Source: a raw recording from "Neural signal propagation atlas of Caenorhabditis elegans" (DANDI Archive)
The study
The authors activate single head neurons of C. elegans one at a time with light, image calcium across the head, and ask how activity passes between neurons and how this compares with the anatomical wiring.

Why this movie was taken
It is one excerpt of one recording among many, collected to measure signal propagation between pairs of neurons; it was not chosen for what it shows. The animal is an immobilized, awake L4 larva (worm 54, strain AML462, wild-type background) with nuclear GCaMP6s (brighter with more calcium) and the light-activated actuator GUR-3/PRDX-2 throughout its neurons. Left: fluorescence; small spots are neuronal nuclei, and much larger blobs are probably not neurons. Right: dF/F against the first 7 s, orange up, blue down, saturating at ±96%, each frame averaged with the one before. A ring marks the two-photon aim from 3 s before the pulse and turns red during it: neuron AVEL, 7.6 to 8.1 s, 27% from left and 60% from top of each panel. Each frame is a maximum projection of about 25 planes, so depth is lost; 2 volumes/s, 0 to 58.99 s. Motion and bleaching are uncorrected: movement gives paired orange and blue edges, and a flash only during the pulse can be laser artefact. Scale not recorded; the view may be rotated or mirrored.

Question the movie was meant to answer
Does calcium change in the targeted neuron or in other head neurons after the pulse, and if so where, when and in which direction?

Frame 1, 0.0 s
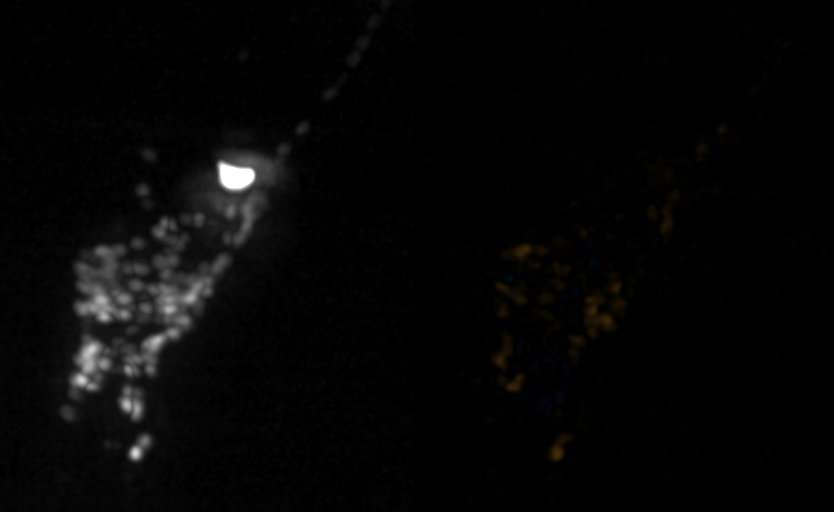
The head nervous system of an awake L4 larva is at rest before stimulation. Its neuronal nuclei pack into ganglia around the nerve ring, the neuropil where most head neurons synapse, while a sparse file of nuclei trailing away from them is probably the ventral nerve cord leading toward the body. The very bright body beside the start of that file is probably not a neuron.

In *C. elegans*, neurons signal largely by graded depolarization, through chemical synapses, gap junctions and released neuropeptides. Depolarization opens voltage-gated calcium channels, and nuclear GCaMP6s reports the resulting calcium with some delay. The target, AVEL, is a premotor command interneuron that in other work promotes backward movement together with AVA and the A-type motor neurons. A two-photon pulse should excite it through GUR-3/PRDX-2, testing which partners it can drive or suppress.

No pulse has been given. Nuclei differ in raw brightness, but this mixes expression, depth and calcium. Against the 7-s baseline, several clusters and the foremost nuclei, probably nearest the nose, are slightly raised and a few regions slightly lowered. These weak differences could be spontaneous activity, early bleaching or small movements, so they mark the background that any evoked response must exceed.

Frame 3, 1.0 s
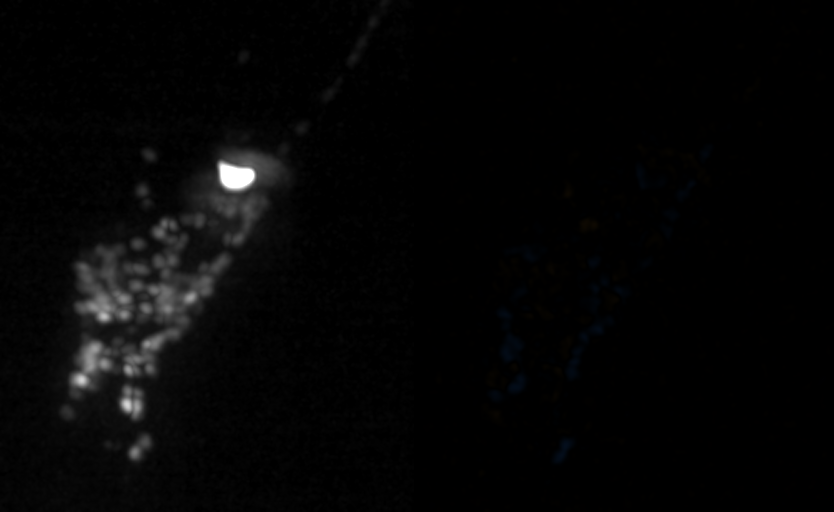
The head neurons are still unstimulated, and the slight excess seen at the start has gone. Raised patches in several ganglia and the foremost nuclei persist at 0.5 s, then fade by 1.0 s. Weak decreases replace them in some of the anterior nuclei and along the ventral edge leading toward the probable nerve cord. The foremost bright nucleus clearly dims in the raw fluorescence too.

Separate groups of neurons changed together within about half a second. In other work nuclear GCaMP6s loses signal over seconds after calcium falls, so this is probably not many neurons relaxing at once. A small shift of the head in depth, perhaps a twitch of the awake animal, explains it better, since several nuclei also change sharpness or overlap. This weakens spontaneous activity as the reading of the earlier raised signals. Real calcium changes in single neurons cannot be excluded, but none stands out, so the pre-pulse background itself fluctuates by this much.

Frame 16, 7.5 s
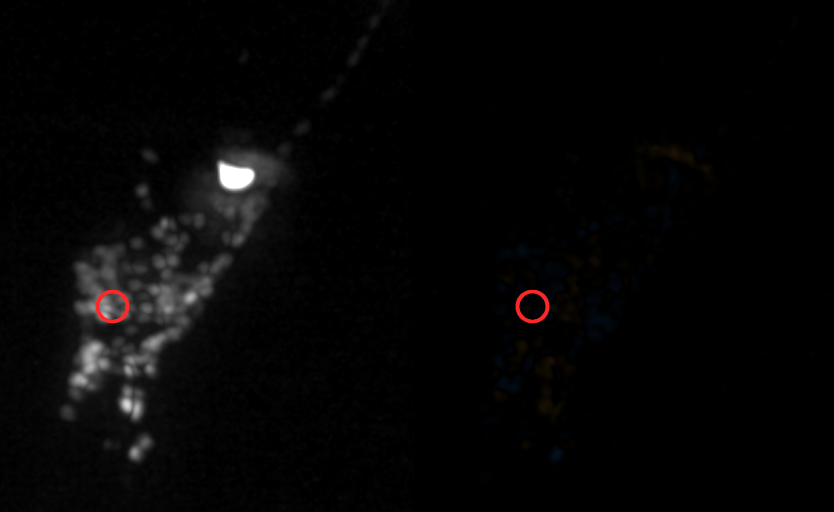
The pulse is just starting on AVEL, and neither AVEL nor any other head neuron has visibly responded. Inside the aiming ring AVEL stays at baseline, which is expected because the frame straddles pulse onset and is averaged with the one before. GUR-3 is a gustatory-receptor-family protein that makes neurons light-sensitive with the peroxiredoxin PRDX-2. Excitation must then raise calcium, and GCaMP6s in the nucleus must bind it, so a lag is likely.

Until the pulse, the network showed only weak changes that came and went. The foremost nuclei alternate between slightly raised and slightly lowered, and a patch of ventral-side nuclei is lowered at 5.5 s, recovers by 6.5 s and is lowered again now. Such quick, reversible changes across separate ganglia strengthen the small-motion reading; residual muscle or pharyngeal contractions could be the cause. Because these decreases were already present at 5.5 s, they should not be read as inhibition by AVEL.

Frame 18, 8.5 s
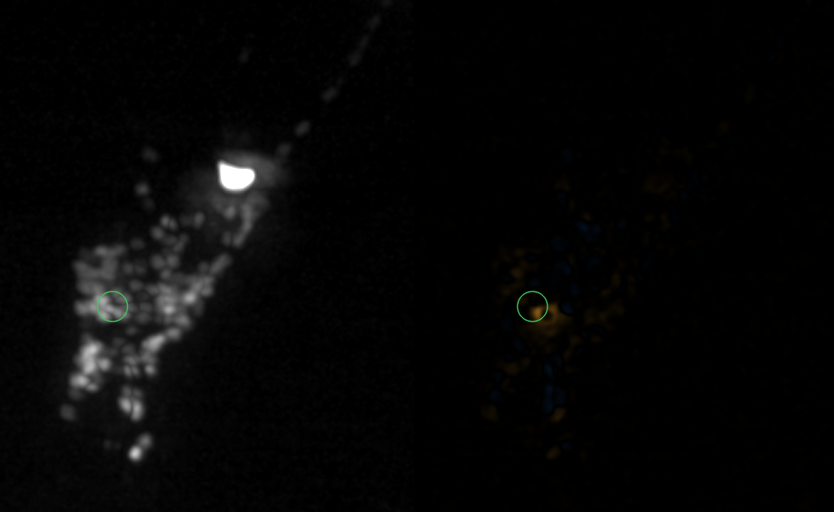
Laser light explains most of the first brightening, but one nucleus inside AVEL's aimed spot stays bright after the pulse and may be starting to fill with calcium. At 8.0 s the signal lifts broadly over the nose-side and ventral part of the spot and the neighbours beyond it. Most of that spread is gone from the raw fluorescence by 8.5 s, as expected of a pulse artefact: in other recordings of this dataset the aimed spot usually flashes for a single volume and drops straight back.

What outlasts the flash is compact. Just inside the ring, to the nose and ventral side of its centre, a nucleus is still about 50% above baseline at 8.5 s, against earlier fluctuations there of about 6%. GUR-3/PRDX-2 could have depolarized this neuron and opened its calcium channels. It could be AVEL or a neighbour caught by the same light, since nuclei overlap in projection. In those other recordings the aimed neuron usually starts to climb only one to three seconds after the pulse, so AVEL's main response may still be to come.

Elsewhere, ventral-side nuclei go from lowered to slightly raised while an anterior file does the opposite. These weak reversals resemble the pre-pulse motion, so no distant neuron can yet be called a responder.

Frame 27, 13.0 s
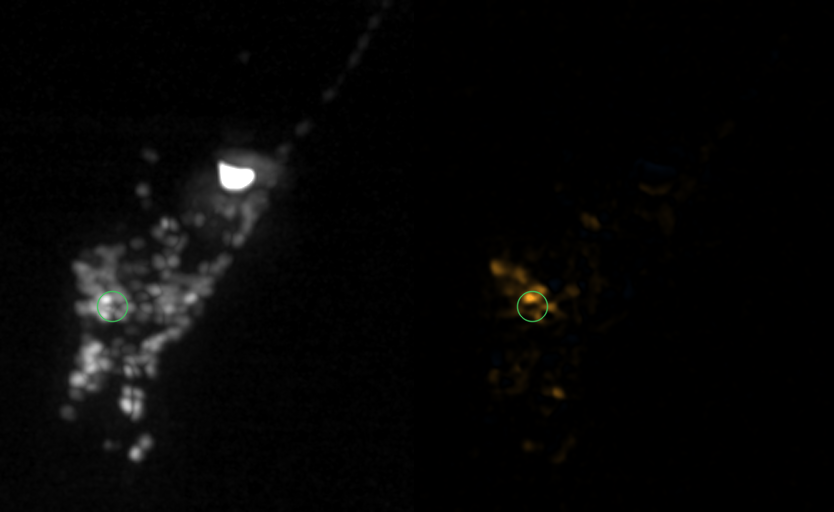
Calcium is now building in a group of neurons around AVEL, at a pace that a direct light response could produce. In other recordings of this dataset, neurons aimed at in the same way usually begin to climb one to three seconds after the pulse and keep rising for several seconds. The early nose-side signal weakens by 10.0 s to about half its 8.5 s level without disappearing. A second nucleus, in the tail-side half of the aimed spot, starts up at about 10.0 s and is about 150% above baseline by 13.0 s, the largest rise in the head. Either could be AVEL, because the light may also have reached both.

A group toward the dorsal and tail side is faint at 9.0 to 10.0 s, and its outermost part is nearly doubled by 11.0 s and level by 12.0 s, ahead of the tail-side nucleus. The sustained, ordered rise favours calcium over motion. AVEL may be recruiting partners: RIM, for example, shares many gap junctions with AVA and AVE, and all three are active in reversals [PMC8570696]. A spontaneous change in network state remains possible.

A distant neuron also joins. One anterior-ganglion nucleus rises from 12.5 s to about 60% above baseline, well beyond its earlier flicker of about 10%, and a ventral neighbour of AVEL is starting upward.

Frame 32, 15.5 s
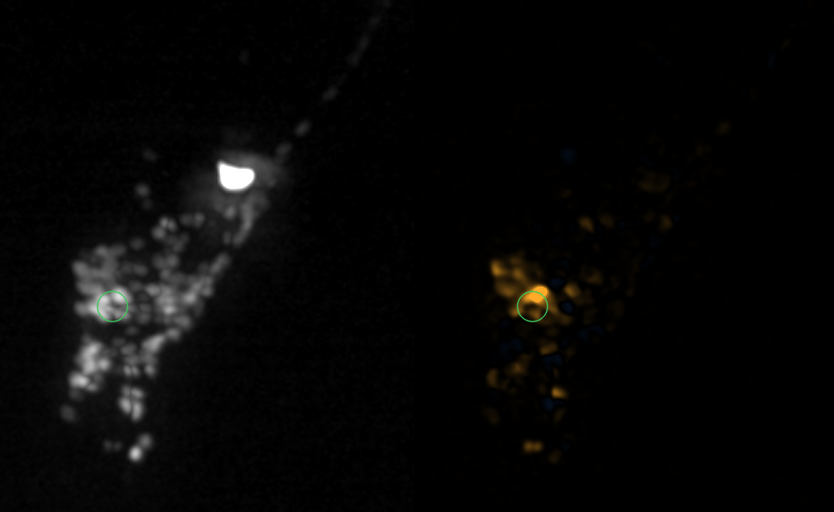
Calcium keeps climbing in the neurons beside AVEL's aimed spot and in the anterior ganglion, although the pulse ended more than 7 s ago. The nucleus in the tail-side half of the spot strengthens until 14.0 s and then levels, while an adjoining nucleus just outside the tail-side edge brightens to join it by 15.0 s. AVEL could be either one or the neuron that lit first on the nose side, since the centre of the spot stays weaker.

A half-second stimulus followed by such a long rise suggests continuing excitation: lingering GUR-3/PRDX-2 signalling, recurrent synaptic or gap-junction drive, or a spontaneous switch in network state. Slow nuclear calcium entry and GCaMP6s kinetics would also prolong the signal.

The anterior-ganglion nucleus roughly doubles its brightness by 14.5 s, and a pair of dim nuclei nearer the nose rises over the same seconds. The response is therefore not confined to AVEL's surroundings. The dorsal, tail-side group stays raised without growing further. The ventral neighbour rises clearly until 14.5 s, then weakens together with the anterior nucleus. Paired increases and decreases appear across the head at 15.5 s, so a small movement may explain both dips. Scattered decreases are still no evidence of inhibition.

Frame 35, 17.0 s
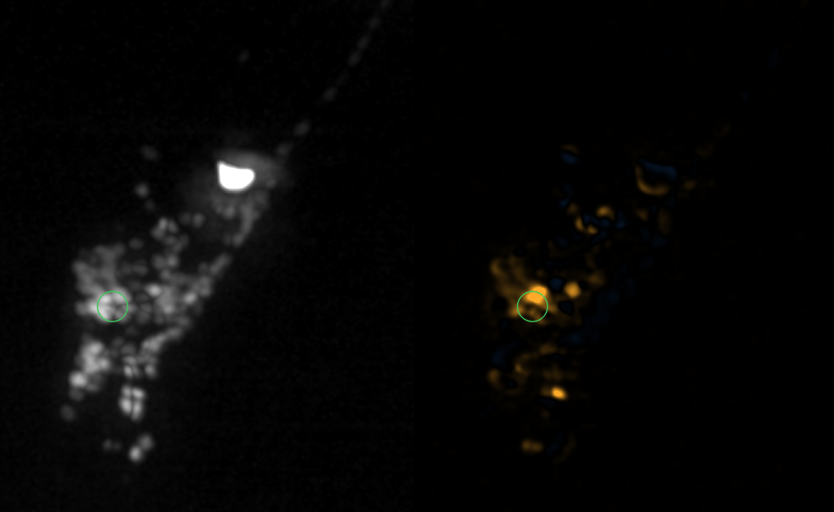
The neurons beside AVEL's aimed spot hold their high calcium, and a ventral neighbour is probably joining them more firmly. Its signal recovers from 15.5 s and by 17.0 s is a compact, strong rise in one nucleus, brighter in the raw fluorescence too. This supports reading its earlier dip as movement. AVEL could be driving it through a synapse or gap junction, but a shared change in network state would look similar. The tail-side pair has stopped growing: its raw fluorescence, which is not saturated, has stayed about two and a half times baseline since 15.0 s, so influx and clearance are probably in balance.

The dorsal, tail-side group fades, from about twice baseline at 15.5 s to about 50% above it at 17.0 s. Its calcium may be falling, but the head is also moving: the bright, probably non-neuronal body gains signal along its nose-side edge and loses it on the opposite edge, as do nuclei near it. The awake animal has probably shifted slightly noseward.

The anterior-ganglion nucleus resumes the climb it began at 12.5 s and passes 150% above baseline by 17.0 s. Because most of its rise came before this shift, it is a stronger candidate for a real calcium response than the movement alone would suggest. The weak ventral-edge decreases still do not show inhibition.

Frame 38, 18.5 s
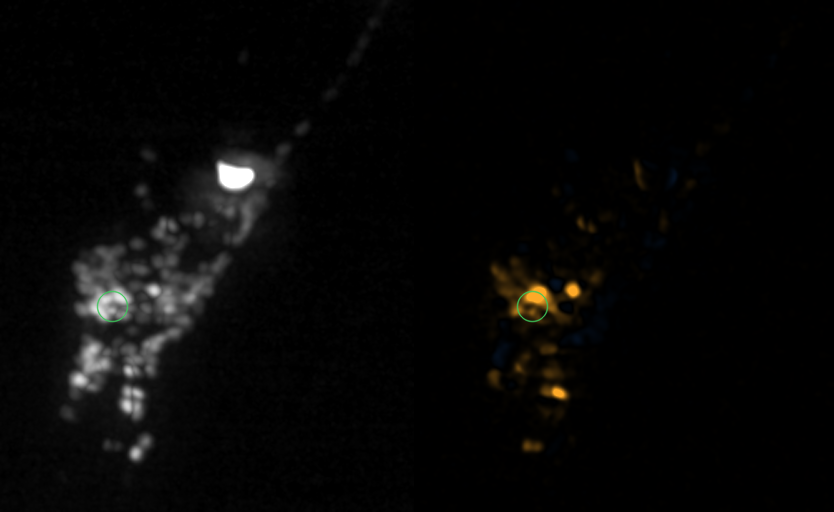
The network around AVEL remains excited about 10 s after the pulse, and calcium is still climbing in one of its ventral neighbours. That neuron strengthens from 15.5 s until it is nearly three times its baseline brightness at 18.5 s. The peak beside AVEL's aimed spot has been level over the same seconds, so the neighbour's rise is unlikely to be spilled light. Such a late ramp fits slow recruitment through several synapses, or neuropeptide release, but a spontaneous network state is not excluded.

The anterior-ganglion nucleus follows almost the same ramp and is also nearly three times baseline, while the motion edges around the bright non-neuronal body weaken and change sides. Two distant neurons rising together, several seconds after those beside the spot, suggest a shared late input. The dim pair nearer the nose stays raised as well.

The dorsal, tail-side group does not regain its earlier strength. It stays about half as raised as at 15.5 s after the motion edges have eased, so at least part of its fall is probably calcium. The first group to rise is thus also the first to decline. Ventral-edge decreases deepen until 18.0 s and then ease, which again argues against reading them as sustained inhibition.

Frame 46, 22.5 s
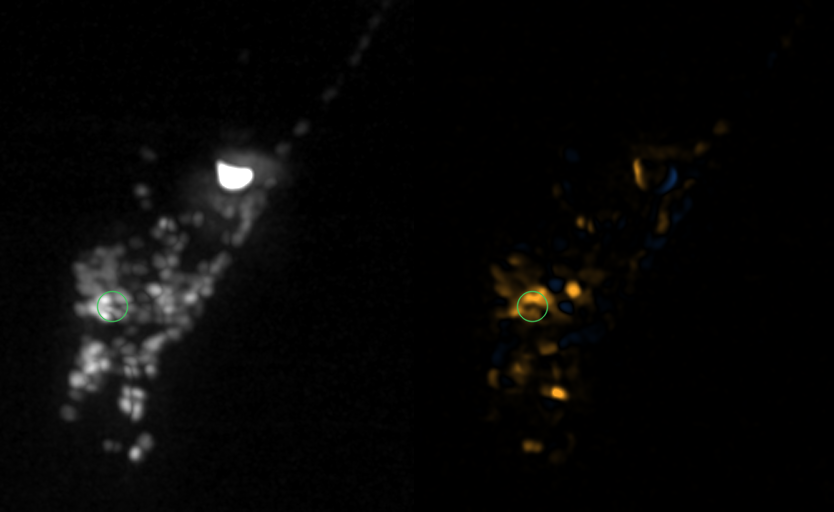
Calcium is starting to fall in the neurons beside AVEL's aimed spot about 14 s after the pulse, while more distant responders hold theirs. The tail-side peak lasts through 19.0 s, then shrinks gradually; the nucleus just outside the spot falls from about 130% to near 80% above baseline by 22.5 s, and the one inside it falls less. Fading excitatory drive, calcium clearance and slow GCaMP6s unbinding would all give such a gentle decline.

The ventral neighbour swings between about two and three times its baseline, dipping around 20.0 to 20.5 s, recovering by 21.0 s and dipping again at 22.5 s. Paired edges return around the bright non-neuronal body from 20.0 s and stay, so such fast dips are probably displacement. The anterior-ganglion nucleus reaches its highest level around 21 s, which favours real calcium on a slower course than near the spot. The dorsal, tail-side group has sunk to about a third of its peak.

A nucleus toward the nose and ventral side of AVEL, weakly raised since about 15 s, is now clearly brighter and could be a late recruit. The head shift may contribute to it. Decreases beside the ventral neighbour and along the ventral side accompany this shift and do not establish inhibition.

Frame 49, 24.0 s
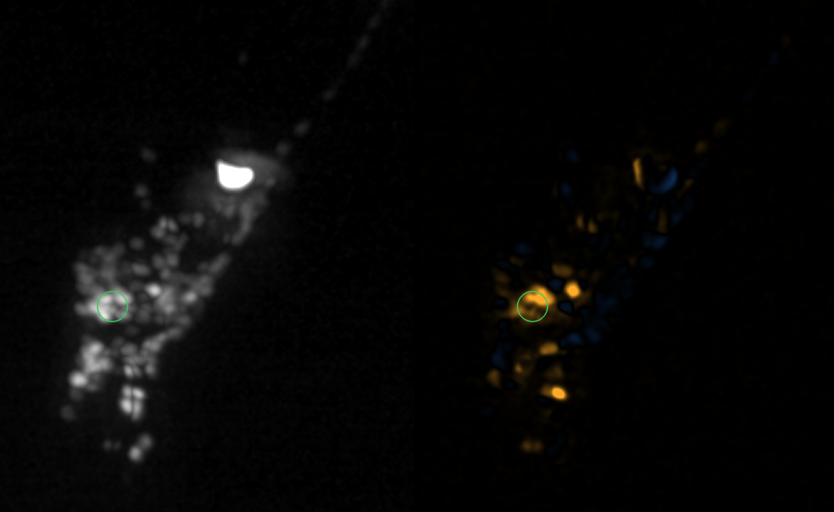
The excited neurons around AVEL are holding or regaining calcium, so the decline I described at 22.5 s has stalled and may not mark the end of the response. The peak on the tail and ventral side of AVEL's spot dips slightly at 23.0 s, then strengthens and broadens by 24.0 s, while the ventral neighbour and the anterior-ganglion nucleus also recover. Calcium still this high some 16 s after a half-second pulse suggests that excitation continues, perhaps through recurrent coupling or a lasting network state, because slow GCaMP6s unbinding could delay a fall but not produce a renewed rise.

The dorsal, tail-side group fades at the same time, and weak decreases spread along the ventral-side nuclei by 24.0 s. Opposing activity between neuron groups could do this, but the paired edges around the bright non-neuronal body remain, so a changed head position or depth could explain these decreases and part of the recovery. Inhibition remains unproven.

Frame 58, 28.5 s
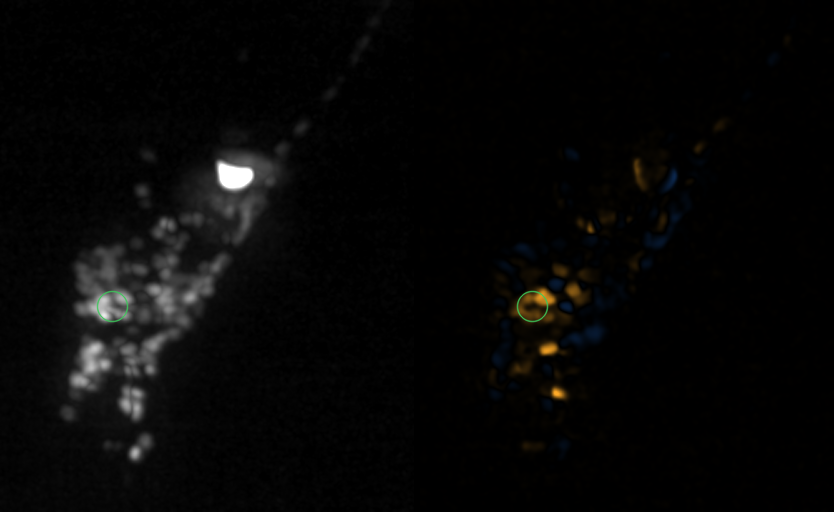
The neurons around AVEL still hold raised calcium about 20 s after the pulse, but those beside the spot are slowly losing it, and the sudden dips on top of this are probably movement. The peak beside AVEL's spot, the ventral neighbour and the anterior-ganglion nucleus all weaken at 25.5 s, recover by 27.0 s and weaken again at 28.5 s. Nuclear GCaMP6s is unlikely to lose and regain so much signal this quickly, whereas a brief shift of the head in depth or position would dim some nuclei and favour others.

The renewed rise at 24.0 s could therefore also be movement, so it is weaker evidence for continuing excitation than I suggested. Between dips the ventral and anterior nuclei return close to their earlier strength, but the tail-side peak comes back lower: its outer nucleus is now well under half its 15 to 19 s level. This fits calcium clearance beside AVEL while more distant neurons stay active.

The nucleus nose-side and ventral of the spot is especially clear at both dips, so movement affects it too. Beneath that it has climbed slowly from near baseline at 13 s to about twice baseline now, which would suit a late recruit, though a lasting change in head depth could also expose it. The ventral-side decreases fluctuate too, leaving inhibition unproven.

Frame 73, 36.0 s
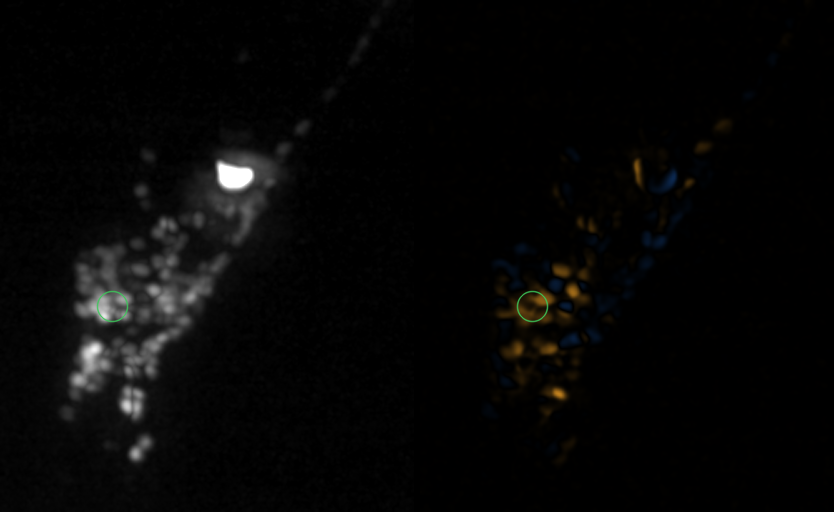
The excited group around AVEL is now probably in a true decline, with calcium lower but still above baseline about 28 s after the pulse. The peak at the tail and ventral edge of AVEL's spot weakens by 30.0 s and, unlike the earlier dips, does not recover by 36.0 s. The anterior-ganglion nucleus is still strong at 30.0 s, then drops by 31.0 s and stays reduced. Paired edges around the bright non-neuronal body change little overall, so a new displacement is a less likely cause. Fading excitatory drive and calcium clearance would fit this gradual fall; bleaching may add to it.

Other neurons do not follow. Nuclei on the ventral and tail side of AVEL remain raised, and a dorsal anterior-ganglion nucleus gains a modest signal from 30.0 s that persists. This neuron could be a late recruit or spontaneously active, though the lasting head shift could have exposed it. The ventral-side decreases still overlap the motion edges, so inhibition remains unproven.

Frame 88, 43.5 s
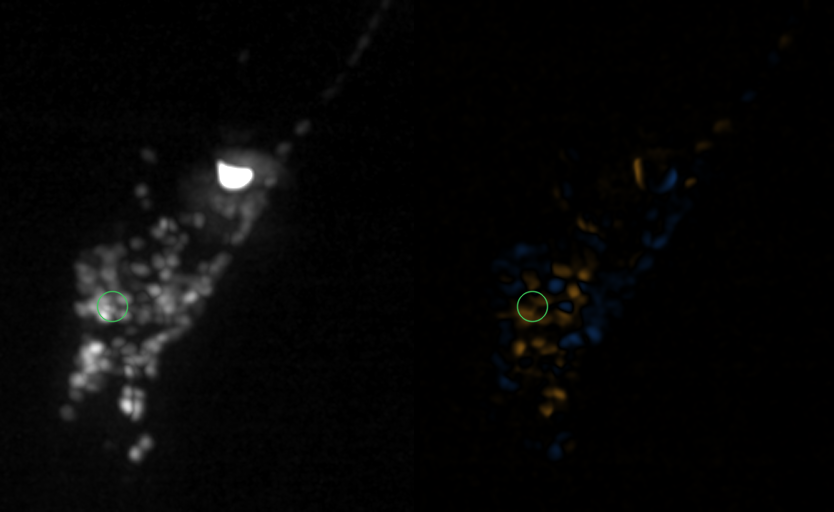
The excited group around AVEL keeps relaxing, and by 43.5 s, about 35 s after the pulse, little of its original peak remains. The two nuclei at the tail side of AVEL's spot fall from roughly 25 to 40% above baseline to about 10% or less, which fits fading excitatory drive, calcium clearance and perhaps bleaching. A nucleus just nose-side and ventral of the spot brightens at 38.5 and 41.0 s and then weakens, as it did during earlier dips, so movement is more likely than renewed recruitment.

The more distant responders follow later. The ventral neighbour and the anterior-ganglion nucleus are both still nearly twice baseline at 36.0 s; both drop sharply by 39.5 s, recover only in part and average about 30% above baseline by 43.5 s. Fast dips shared by the two are probably movement, but the lower level they return to suggests that their calcium is now falling as well.

Several nuclei on AVEL's ventral and tail side stay raised. Some neurons could still be active, but the unchanged paired edges around the bright non-neuronal body show that the head has not returned to its baseline position, so part of this signal is probably displacement. The wider ventral-side decrease at 43.5 s resembles one at 37.0 s that reversed, so it does not establish inhibition.

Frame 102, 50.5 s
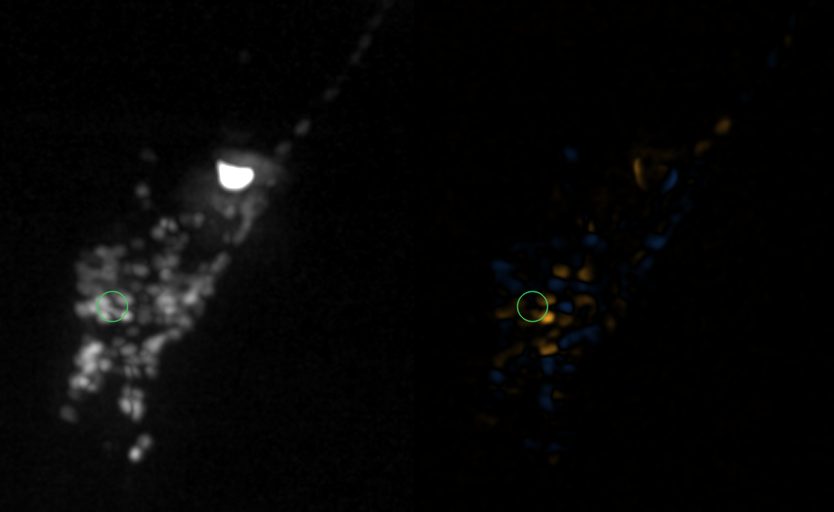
The neurons that formed the peak at the tail side of AVEL's spot have returned close to baseline, and the signal that switches on and off now belongs to a different nucleus and mostly follows the head's position. This nucleus lies on the ventral edge of the spot, slightly noseward. It is clear at 44.5 and 46.0 s, fades from 47.0 to 49.5 s and is clear again at 50.5 s, while the tail-side nuclei stay within about 10% of baseline throughout. More than 36 s after the pulse, calcium clearance there appears nearly complete.

The late-rising nucleus farther toward the nose and ventral side strengthens and weakens with the ventral-edge nucleus, whereas a dorsal anterior-ganglion nucleus does the opposite. A head moving between two positions or depths explains this trade better than repeated network bursts; residual pharyngeal or muscle contraction is a possible cause. Some neurons at the ventral edge may still hold raised calcium, but it cannot be separated from this movement.

Two small lowered nuclei ventral and tailward of AVEL persist in both positions. For the more ventral one, nearby brightness is largely preserved, so it has probably just been displaced. The other has dimmed gradually since about 10 s, to roughly 45% below baseline, with no bright neighbour to account for it. It is the better candidate for a real fall in calcium, although a change of depth remains possible.

